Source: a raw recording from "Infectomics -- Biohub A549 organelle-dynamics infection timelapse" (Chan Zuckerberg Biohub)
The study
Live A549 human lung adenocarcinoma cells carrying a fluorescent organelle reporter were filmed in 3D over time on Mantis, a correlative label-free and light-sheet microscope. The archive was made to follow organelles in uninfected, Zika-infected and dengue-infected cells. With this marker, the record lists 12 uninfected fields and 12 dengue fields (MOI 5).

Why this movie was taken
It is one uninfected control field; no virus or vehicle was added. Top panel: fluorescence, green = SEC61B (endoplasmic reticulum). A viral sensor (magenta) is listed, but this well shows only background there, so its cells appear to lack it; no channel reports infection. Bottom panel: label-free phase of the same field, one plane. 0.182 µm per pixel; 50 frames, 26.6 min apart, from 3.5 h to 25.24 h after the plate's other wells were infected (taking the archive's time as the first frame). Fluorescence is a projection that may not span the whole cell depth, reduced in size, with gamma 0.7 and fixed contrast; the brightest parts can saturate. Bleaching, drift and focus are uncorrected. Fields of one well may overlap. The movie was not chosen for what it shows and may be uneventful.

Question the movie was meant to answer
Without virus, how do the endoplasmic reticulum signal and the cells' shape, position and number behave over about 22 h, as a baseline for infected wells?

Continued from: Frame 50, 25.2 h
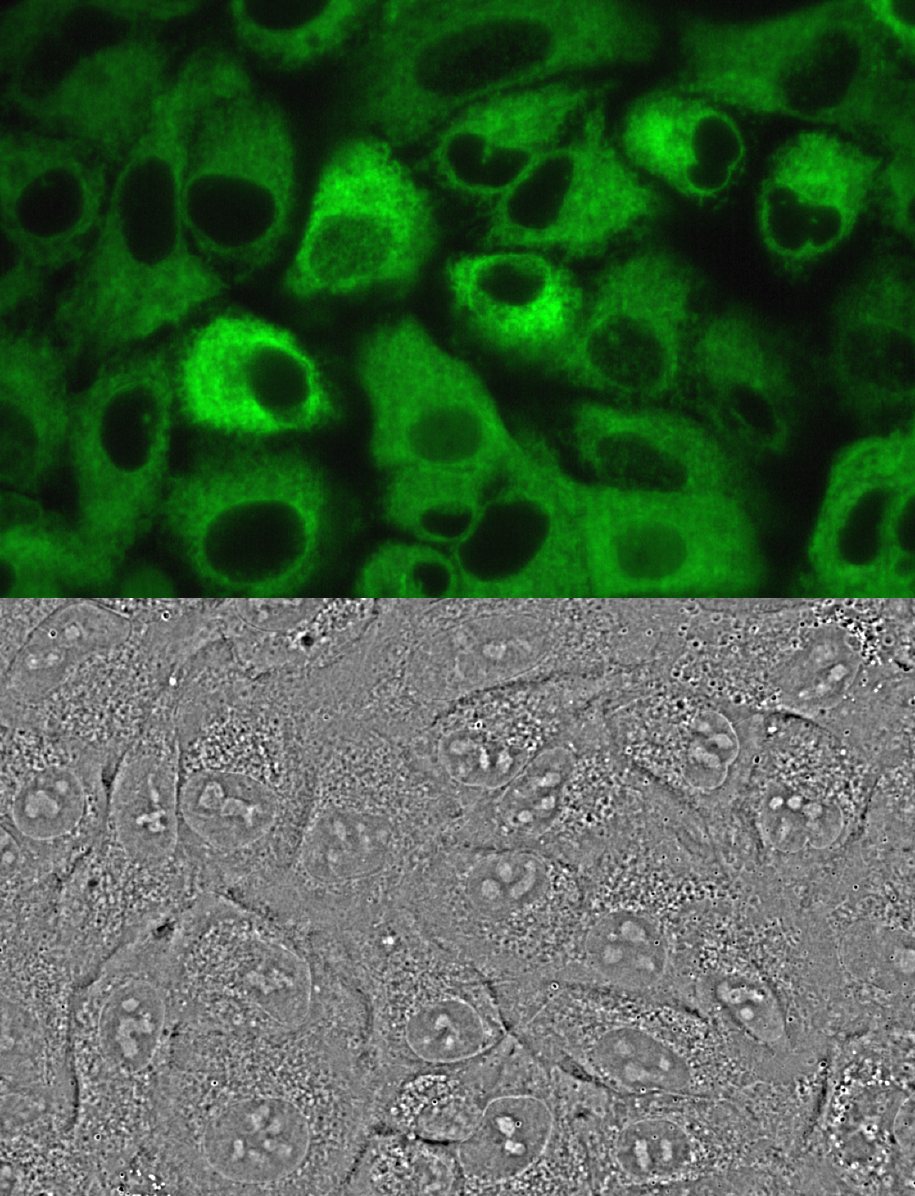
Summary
These A549 cells grow as a motile sheet in which each cell's ER moves, gathers and spreads with its body. From 3.5 to 6.6 h, cells trade territory by retraction and spreading, and the brightest left-hand cell contracts reversibly. At least ten cells then divide, with daughters clear by about 7.9, 10.2, 12.4, 13.7, 17.3 (three cells), 23.0, 23.5 and 24.8 h. Two more, mostly out of view, probably divide at the upper-left corner (9.3 to 9.7 h) and left edge (22.1 to 23.9 h).

In each division the cell rounds, usually within one or two frames. Its ER surrounds a reporter-poor centre, probably chromosomes and spindle, and is shared between the daughters. They respread while ER-bounded nuclei re-form and enlarge, probably through nuclear import. From round cell to re-formed nucleus takes roughly 1.3 to 2 h. Growth and spreading reduce the bare central gap to a remnant by 15.0 h and close it by 20.4 h. By 25.2 h the sheet is denser, its cells are generally more compact, and the newest daughters are still respreading.

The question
The movie answers this partly: clearly for shape and behaviour, less so for ER amount and population size. Without virus, the ER stays perinuclear to reticular in interphase and changes sharply only when cells round, contract or divide (7.0 to 14.1 h, 16.8 to 18.1 h, 22.6 to 25.2 h). Visible nuclei rise from roughly 20 to roughly 30 (3.5 versus 25.2 h), though cells also cross the edges. I saw no clear death. The median reporter signal across cell area falls by about a quarter, and the brightest cells dim. Two other uninfected fields dim by about a third, so bleaching or another shared imaging change is likelier than ER loss; saturation, focus and thickness also limit this reading. One field cannot show variation between fields, and nothing here shows what dengue does.

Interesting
1. Several young nuclei are notched toward the main ER mass (8.4 h; upper-right pair, 25.2 h). The envelope may re-form around a centrosome or leftover spindle microtubules; in HeLa cells, misplaced microtubules at telophase produce lobed nuclei [PMC4350100]. I am fairly sure of the notches but unsure of the cause. Labelling chromatin, lamin and centrosomes, with brief microtubule depolymerisation at mitotic exit, would test it.

2. One cell's ER-rimmed inclusion grows from about 2.7 µm across (6.6 h) to 5.4 µm (about 13.5 h), shrinks to 3.2 µm (16.4 h) and is gone by 16.8 h; the cell divides normally by 23.0 h. A similar inclusion also disappears in a second uninfected field of this well. Roughly eightfold growth in volume and a dark interior suggest a vacuole that swelled and emptied more than a lipid droplet being consumed. Its growth and loss are secure because the ER hole follows; its identity is not. Neutral-lipid dye, a fluid-phase tracer and a lysosome marker would separate these.

3. Refractile granules, conspicuous at 3.5 to 15.0 h, fall to roughly half by 25.2 h. Cells may be using stored lipid or diluting granules by division, or granule-rich cells may have left the field. Lamellar bodies are less likely, since in A549 cells they were reported only after weeks of quiescent culture, when earlier lipid bodies were plain droplets [PMC5085087]. My confidence is low: phase shows one plane, and another uninfected field of this well shows no such fall. Phase z-stacks with lipid-droplet and lamellar-body markers, with and without lipolysis inhibition, would test this.

